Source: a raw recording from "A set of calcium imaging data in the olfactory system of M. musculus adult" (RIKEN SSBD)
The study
In vivo two-photon calcium imaging at several levels of the adult mouse olfactory system, comparing activity during nasal airflow (natural breathing, artificial sniffing or continuous flow) and during odors at several dilutions. Most recordings are narrow strips scanned at about 28 Hz to follow single sniff cycles.

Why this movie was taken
It is one of many odor trials. A living, tracheotomized mouse is imaged in the olfactory bulb; the signal is from GCaMP3 in mitral/tufted cells (probably dendrites in glomeruli, inferred). Odor: octylamine 1:100 (inferred from a label), for 12 s; onset at about 55 s is inferred, not recorded. Artificial sniffing, about 0.6 s per cycle (inferred). Both panels show the same 362 x 24 µm strip, about 0.66 µm per displayed pixel. Top: fluorescence (gray). Bottom: dF/F against the mean of 48-53 s; black no change, red to yellow to white increase, blue to cyan decrease, blurred by 4 µm. 289 frames, 0.097 s apart, each averaging 3 scans, cover 48.0-75.8 s of an 81 s recording. No motion or bleaching correction; detector offset not subtracted.

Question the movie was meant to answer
Does mitral/tufted cell calcium change around the odor exposure and with the sniff cycle, and if so where and when?

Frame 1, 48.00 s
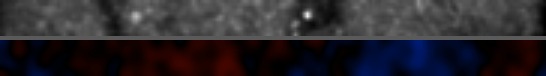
The strip crosses the input layer of the mouse olfactory bulb, where mitral and tufted cells probably spread their dendritic tufts inside glomeruli. In the mouse generally, each glomerulus gathers the axons of sensory neurons expressing one odorant receptor. Those axons release glutamate onto the tufts, and the resulting depolarization and spiking let calcium in, which GCaMP3 reports with a lag of some hundreds of milliseconds. Periglomerular and short-axon cells inhibit the same circuit, so an odor can raise calcium in one glomerulus and lower it in another. Airflow alone can also drive sensory neurons, partly through their mechanical sensitivity, so each artificial sniff may pace the bulb before octylamine arrives.

At this moment, about 7 s before the inferred odor onset, the tissue is at rest apart from sniffing. GCaMP3 fills three stretches of fine-textured neuropil, roughly 70 to 130 µm long and so glomerulus-sized, separated by two dark gaps that are probably vessels or unlabelled periglomerular cells. A compact bright spot in the wider gap may be a labelled process or small cell body. Calcium sits slightly above baseline in the middle stretch and slightly below in the stretch beyond the wide gap. This weak, opposite pattern could reflect sniff phase, spontaneous activity or noise; one frame cannot say.

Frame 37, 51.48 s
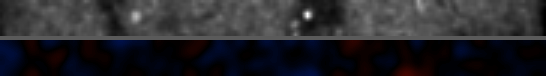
The mitral and tufted cell tufts beyond the wide gap are not at rest: their calcium rises and falls with the artificial sniff, before any odor is expected. Crests return about every 0.6 s (near 48.4, 48.9, 49.5, 50.1, 50.7 and 51.3 s), each swinging roughly 10% together across the neuropil nearest the gap. Airflow probably stimulates this glomerulus's sensory axons on every sniff, partly through the mechanical sensitivity known in mouse olfactory sensory neurons [PMC7378796]; trace odor in the carrier air is another possible source.

The far end of the same stretch stays flat, so tissue movement or focus shared with the breathing pump explains the rhythm poorly, and the compact bright spots shift by less than 0.1 µm with each sniff. The first and middle stretches carry only a faint rhythm, about 1% in amplitude, and the middle one crests at a different sniff phase. The opposite pattern at the start therefore probably reflects sniff phase, differing between glomeruli, rather than lasting differences in activity.

No putative glomerulus shows a sustained rise.

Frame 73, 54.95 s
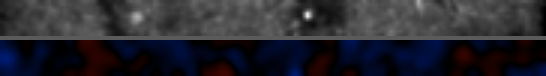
The tufts beyond the wide gap keep following the sniff, and this rhythm then weakens. Calcium crests near 52.0, 52.5, 53.0, 53.7 and 54.3 s, spanning about 70 µm of neuropil at half-height. The crest near 52.5 s, about 9% above baseline, is the largest; it stands out but belongs to the regular series, so it need not be a spontaneous burst. A stronger airflow pulse or chance recruitment of more spikes could explain its size.

Afterward each crest is lower, and the one due near 54.85 s stays slightly below baseline. Weaker sensory drive, growing local inhibition, or the first octylamine reaching the nose could do this, since the odor onset is only inferred. The first and middle stretches carry at most a faint rhythm, and the far end of the stretch beyond the gap carries none that rises above noise, so airflow drives these neighbouring inputs very unequally.

By 54.95 s no sustained odor response has appeared, and the slight lowering in the middle stretch is too weak to call inhibition.

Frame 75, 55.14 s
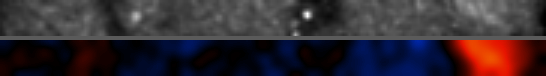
The tufts at the far end of the stretch beyond the wide gap abruptly load with calcium, the first strong response in the strip. They are only faintly above baseline at 55.05 s, no more than the usual flicker, yet by 55.14 s calcium is clearly up, by about 30%, across about 50 µm, and an oblique band of neuropil brightens in the raw fluorescence. The compact bright spots stay in place, so tissue movement is an unlikely cause.

The timing fits octylamine arriving on a sniff, probably driving sensory axons that release glamutate onto tufts sharing one receptor's input. Three other octylamine trials of this field show the same abrupt rise between 54.8 and 55.2 s, so a spontaneous burst is very unlikely.

The response stops sharply at the neighbouring neuropil, so this stretch probably holds two glomeruli, the nearer one paced by airflow and the far one not. The nearer tufts are now below baseline and missed their latest sniff crest just before the far end rose. Octylamine may already be quieting them, but the far-end tufts' own activity cannot yet be named as the cause.

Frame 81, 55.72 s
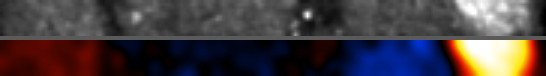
Two neighbouring glomeruli respond to octylamine in opposite directions. The far-end tufts complete their calcium rise in about 0.3 to 0.4 s, peak near 55.5 s and dip slightly by 55.72 s; clipping may hide part of the peak. Their fixed edge supports a separate glomerulus about 55 µm across in this strip, with a mottled texture that probably reflects intertwined dendrites.

The tufts beside them, which had followed every sniff, lose that rhythm and sink to about 12 to 13% below baseline, lower than the troughs between earlier sniffs. Bleaching or slow drift would not stop the rhythm, and the other octylamine trials show the same drop, so this is odor-timed suppression of ongoing activity. Its cause is not visible. Periglomerular or short-axon cell inhibition is possible, but octylamine could instead reduce the airflow-driven input itself; in another imaging study, suppression in these cells nearly always came with reduced glutamate input [PMC8059884].

The first stretch, at the opposite end, now rises weakly, reaching about 10% by 55.72 s, which may be a slower, weaker response. The middle stretch lies only a few percent below baseline.

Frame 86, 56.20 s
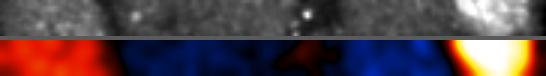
The tufts of the first glomerulus, at the end of the strip opposite the strongest responder, now clearly join the response. Their calcium stays weakly raised until 56.01 s, then climbs steeply across the whole stretch to about 30% by 56.20 s and stops at the narrow dark gap. The weak rise just before was therefore probably the start of a real, later octylamine response. Weaker receptor activation or slower recruitment of mitral/tufted firing could explain the delay.

The far-end tufts dip at 55.72 s, then gain calcium again and crest a second time near 56.0 s, about half a second after the first crest; clipping hides the true height. The first glomerulus also rises in two steps about half a second apart. This spacing is close to the 0.6 s rhythm already seen before odor, so each sniff probably delivers a fresh dose, and each glomerulus answers with its own latency.

The tufts beside the far-end glomerulus stay suppressed, 12 to 13% below baseline and almost flat, so the sniffs that drive their neighbour leave them silent. The middle stretch is a few percent below baseline, too little to identify inhibition.

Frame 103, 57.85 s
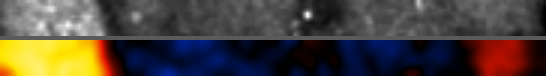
The two excited glomeruli now take opposite courses: tufts at the far end lose most of their calcium while those of the first glomerulus keep loading. Far-end tufts show one more small crest near 56.55 s, then fall steeply to about 18% above baseline by 57.85 s. The first glomerulus climbs as a staircase, with pauses near 56.5, 57.0 and 57.6 to 57.8 s, so successive sniffs probably add calcium faster than GCaMP3 decay removes it.

If octylamine is still flowing, as the inferred timing implies, failing delivery cannot easily explain both courses. The far-end tufts probably lose drive through sensory adaptation, presynaptic inhibition of sensory axons or local periglomerular inhibition, with GCaMP3's slow decay smoothing the fall. The first glomerulus probably keeps receiving input. Inhibition between the two is possible but untested.

The tufts beside the far-end glomerulus stay about 12 to 14% below baseline until 57.1 s, then begin to recover, reaching about -5% by 57.85 s with small sniff-spaced humps returning. Recovery starts as the neighbour's calcium collapses, which fits release from inhibition but also a slow rise in their own drive. The middle stretch remains a few percent below baseline.

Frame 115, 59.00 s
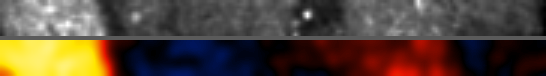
The tufts between the wide gap and the far-end glomerulus pass from suppression to excitation. Their calcium is still below baseline at 58.23 s, crests near 10% at 58.5 to 58.6 s, pauses until 58.8 s, and climbs to about 14% by 59.00 s, strongest on the side nearer the far-end glomerulus. The steps follow the sniff spacing of about 0.6 s, so the brief sag is probably the interval between sniffs rather than a failed burst.

This could be a late octylamine response through a weakly activated receptor, or release from inhibition as the neighbour quiets. The other octylamine trials also show suppression here followed by excitation 3 to 4 s after the far-end onset, which argues against a spontaneous burst. Fine processes visible there before the rise keep their places, so a focus shift is not the main cause.

Far-end calcium fades to baseline, completing a transient response of about 4 s while odor is presumably still present. The first glomerulus reaches its peak near 58.0 s, with a second crest near 58.7 to 58.8 s, so its mitral/tufted cells are probably still driven sniff by sniff. The middle stretch remains weakly below baseline.

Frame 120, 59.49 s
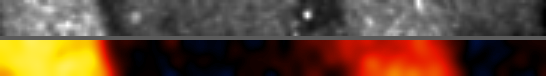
The tufts between the wide gap and the far-end glomerulus keep loading with calcium, so the weak rise at 59.00 s becomes a clear third excitatory response. Average calcium climbs from about 14% to 32% above baseline, starting strongest around a few fine processes and then filling in between them by 59.49 s. The rise covers about 70 µm at half-height, nearly the same neuropil that followed the sniffs before odor and was then suppressed, which identifies one glomerulus changing its response over time. Those processes keep their places, so a focus shift is an unlikely main cause.

The far-end tufts stay near baseline right up to the shared edge, supporting two separate glomeruli. Slow recruitment through a weakly activated receptor, or release from inhibition after the neighbour quieted, could explain the delay of about 4 s; the order of events fits both.

The first glomerulus stays strongly raised but eases slightly, from about 91% to 84%. The middle stretch returns from slightly below to near baseline, perhaps from waning weak inhibition or merely drift.

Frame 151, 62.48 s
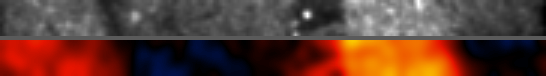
The third glomerulus, between the wide gap and the far-end tufts, takes over as the most active while the first loses its drive. Averaged over sniffs, third-glomerulus calcium climbs to about 60% by 61 to 62 s and holds there. On top of this, each sniff again adds and removes roughly 10 to 20%, with crests near 59.8, 60.45, 60.9, 61.5 and 62.2 s, so the rhythm lost during suppression has returned on a raised level. The low value at 62.48 s is a trough between sniffs, not waning drive.

The first glomerulus declines gradually from about 59 s, is still near 75% at 60.45 s, then falls faster to about 24% by 62.48 s, probably through adaptation or presynaptic inhibition, since odor is presumably still present. The third began rising before this faster fall, so release from inhibition by the first is an unlikely trigger. Inhibition in the other direction fits the order but is untested.

A thin curved process in the wide gap brightens alongside the third glomerulus and reaches its edge. It is probably a neurite of an active cell, although out-of-focus light could contribute.

The far-end tufts and the middle stretch stay near baseline.

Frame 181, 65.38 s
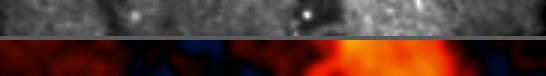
The third glomerulus keeps firing with each sniff while its average level crests and then eases. Averaged over sniffs, calcium rises slightly to nearly 70% near 63.3 s and declines to about 50% by 65.4 s. Individual sniffs add roughly 10 to 20% throughout, so airflow or odor arriving with each sniff still drives these tufts while something slower, such as adaptation or local inhibition, lowers their mean. The curved process in the wide gap follows the same sniff rhythm at nearly the same phase, which strengthens the case that it belongs to an active cell of this glomerulus, although scattered light from the tufts could share the rhythm.

First-glomerulus tufts decline more slowly than before, from about 24% to about 10% above baseline by 65.38 s. The inferred odor period has not ended, so adaptation or presynaptic inhibition remains likelier than odor removal. Their decline continues both while the third rises and while it falls, giving no support to inhibition by the third.

The middle stretch carries only a faint sniff rhythm near baseline. The far-end tufts stay flat, so they have not responded again.

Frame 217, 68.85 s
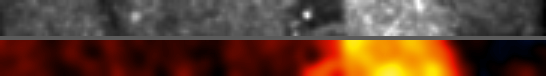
Around 67.0 s, the inferred end of octylamine, three glomeruli change together, which suggests that the circuit responds to odor offset. The middle stretch, unresponsive until now, steps up to about 10% above baseline within roughly 0.4 s and stays there. First-glomerulus tufts rise briefly from about 8% to 18% near 67.5 s and fade by 68.4 s. Both changes recur at this time in three other octylamine trials, while the far-end tufts stay flat, so slow focus drift is an unlikely cause. Rebound or release from weak suppression could explain them; offset responses are known in mouse juxtaglomerular cells [PMC3578271]. A pressure or flow change as the odor valve closes is an alternative.

The third glomerulus sinks to a sniff average of about 42% just before 67 s, then regains about 60% by 68.4 s, still rising and falling with each sniff. This recovery is less consistent between trials, so its link to offset is uncertain. Odor lingering in the nasal mucus, an offset rebound or mutual excitation among the tufts could sustain it; GCaMP3 decay alone cannot explain a rise. The curved process in the gap remains raised with the tufts.

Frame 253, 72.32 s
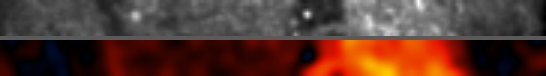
The third glomerulus remains strongly active after the inferred odor end, and each sniff still drives it. Calcium swings by about 15 to 25% per sniff, larger than the roughly 10% before odor, while the sniff average eases from about 60% near 69 s to about 44% by 72 s. Drive is probably weakening as octylamine clears from the nose or as adaptation and local inhibition build. Activity still high about 5 s after the inferred odor end, and still paced by sniffing, needs continuing input or firing, rather than GCaMP3 decay alone. The curved process stays raised with the tufts.

The middle stretch holds its step of about 10% and shows a small sniff rhythm of its own, cresting almost opposite in phase to the third glomerulus. A focus or motion effect shared by the strip would not give opposite phases, so both are probably neural. Each glomerulus seems to have its own preferred sniff phase, as expected if airflow or residual odor reaches different inputs and local inhibition at different moments.

First-glomerulus tufts sink to baseline by about 70 to 71 s, completing their response. The far-end tufts remain near baseline.

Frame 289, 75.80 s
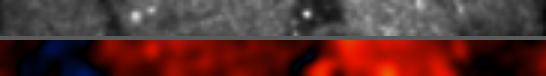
The third glomerulus slowly loses its average drive but still follows every sniff and has not returned to rest when the recording shown ends. Calcium crests about every 0.6 s, from about 61% near 73.0 s to 50% near 75.4 s, with troughs at 31 to 39%; the moderate level at 75.80 s is close to a trough. The slow decline probably reflects waning input and firing, through odor clearance, adaptation or local inhibition. The associated curved process weakens with the tufts. The other octylamine trials also end with this glomerulus raised and sniff-paced.

The middle stretch stays about 10% above baseline and gains a little more after about 74 s, as a small bright spot emerges beside its compact one. Slow focus drift probably contributes to this last gain, since another small structure brightens at the third glomerulus's far edge, but it does not account for the whole sustained elevation.

First-glomerulus and far-end tufts rest near baseline. Octylamine thus probably excited three glomeruli, each with its own onset and duration, and suppressed one of them first. The middle one stays active after the inferred odor end. Sniff pacing persists in the third glomerulus.

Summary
In the mouse olfactory bulb, sensory axons excite mitral/tufted dendrites within glomeruli, while local interneurons restrain them. GCaMP3 reports the resulting calcium with a lag. Before the inferred octylamine onset (about 55 s), one glomerulus, beyond the wide gap, already followed the artificial sniff, its calcium swinging about 10% every 0.6 s.

Octylamine then gave each glomerulus its own course. Far-end tufts loaded abruptly at 55.14 s, crested about 0.4 s later and again near 56.0 s, and were at baseline by 59.0 s. Meanwhile the sniff-following tufts beside them lost their rhythm and sank about 12% below baseline until 57.1 s. The first glomerulus, at the opposite end, rose in sniff-spaced steps from about 55.6 s, peaked near 58.0 s and then declined. The suppressed (third) glomerulus turned to excitation from about 58.5 s, reached about 70% near 63.3 s, and was still raised and sniff-paced at 75.80 s. Near 67.0 s, the inferred odor end, the middle stretch stepped up about 10% and the first glomerulus rose briefly.

Receptor sensitivity, adaptation and local inhibition could set these different courses.

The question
The movie answers most of it. Mitral/tufted calcium changes around the inferred odor exposure, with excitation in three glomeruli, early suppression in one of them, and changes at the inferred offset. Three other octylamine trials of the same field repeat this sequence, with the far-end rise between 54.8 and 55.2 s, so spontaneous events are unlikely. No blank-air trial or recorded valve time was available, so flow changes at valve switching are not excluded.

Calcium also changes with the sniff cycle. The third glomerulus oscillates at about 1.66 cycles per second before odor, loses this while suppressed, and regains it with larger swings that last to the end. The far-end tufts outside their response stay flat, which argues against movement. Early responses in the far-end and first glomeruli also build in sniff-spaced steps. Without an airflow record, the phase relative to inhalation is unknown, and GCaMP3's slow kinetics blunt the swings.

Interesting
1. The third glomerulus reverses its response: sniff-driven at rest, suppressed for about 2 s while its neighbour fires, then strongly excited as the neighbour quiets. I am confident of the order, which repeats across trials, but not of the cause. Lateral inhibition, reduced airflow-driven input and slow recruitment all fit; another study found such suppression usually accompanied by reduced glutamate input [PMC8059884]. Imaging glutamate or sensory axons with local GABA receptor block could separate them.

2. The middle stretch switches on within about 0.4 s near 67.0 s, as the first glomerulus rises briefly. Both recur in the other trials, so focus drift is unlikely. An offset response is probable, and a valve-linked flow change possible. Varying odor duration, with blank-air trials and recorded valve timing, would test this.

3. A thin curved process in the wide gap rises, persists and weakens with the third glomerulus and shares its sniff phase. It may be a mitral/tufted neurite joining that glomerulus. The co-activity is clear; the connection is a guess, since scattered light could contribute. A high-resolution z-stack with single-cell dye filling could trace it.

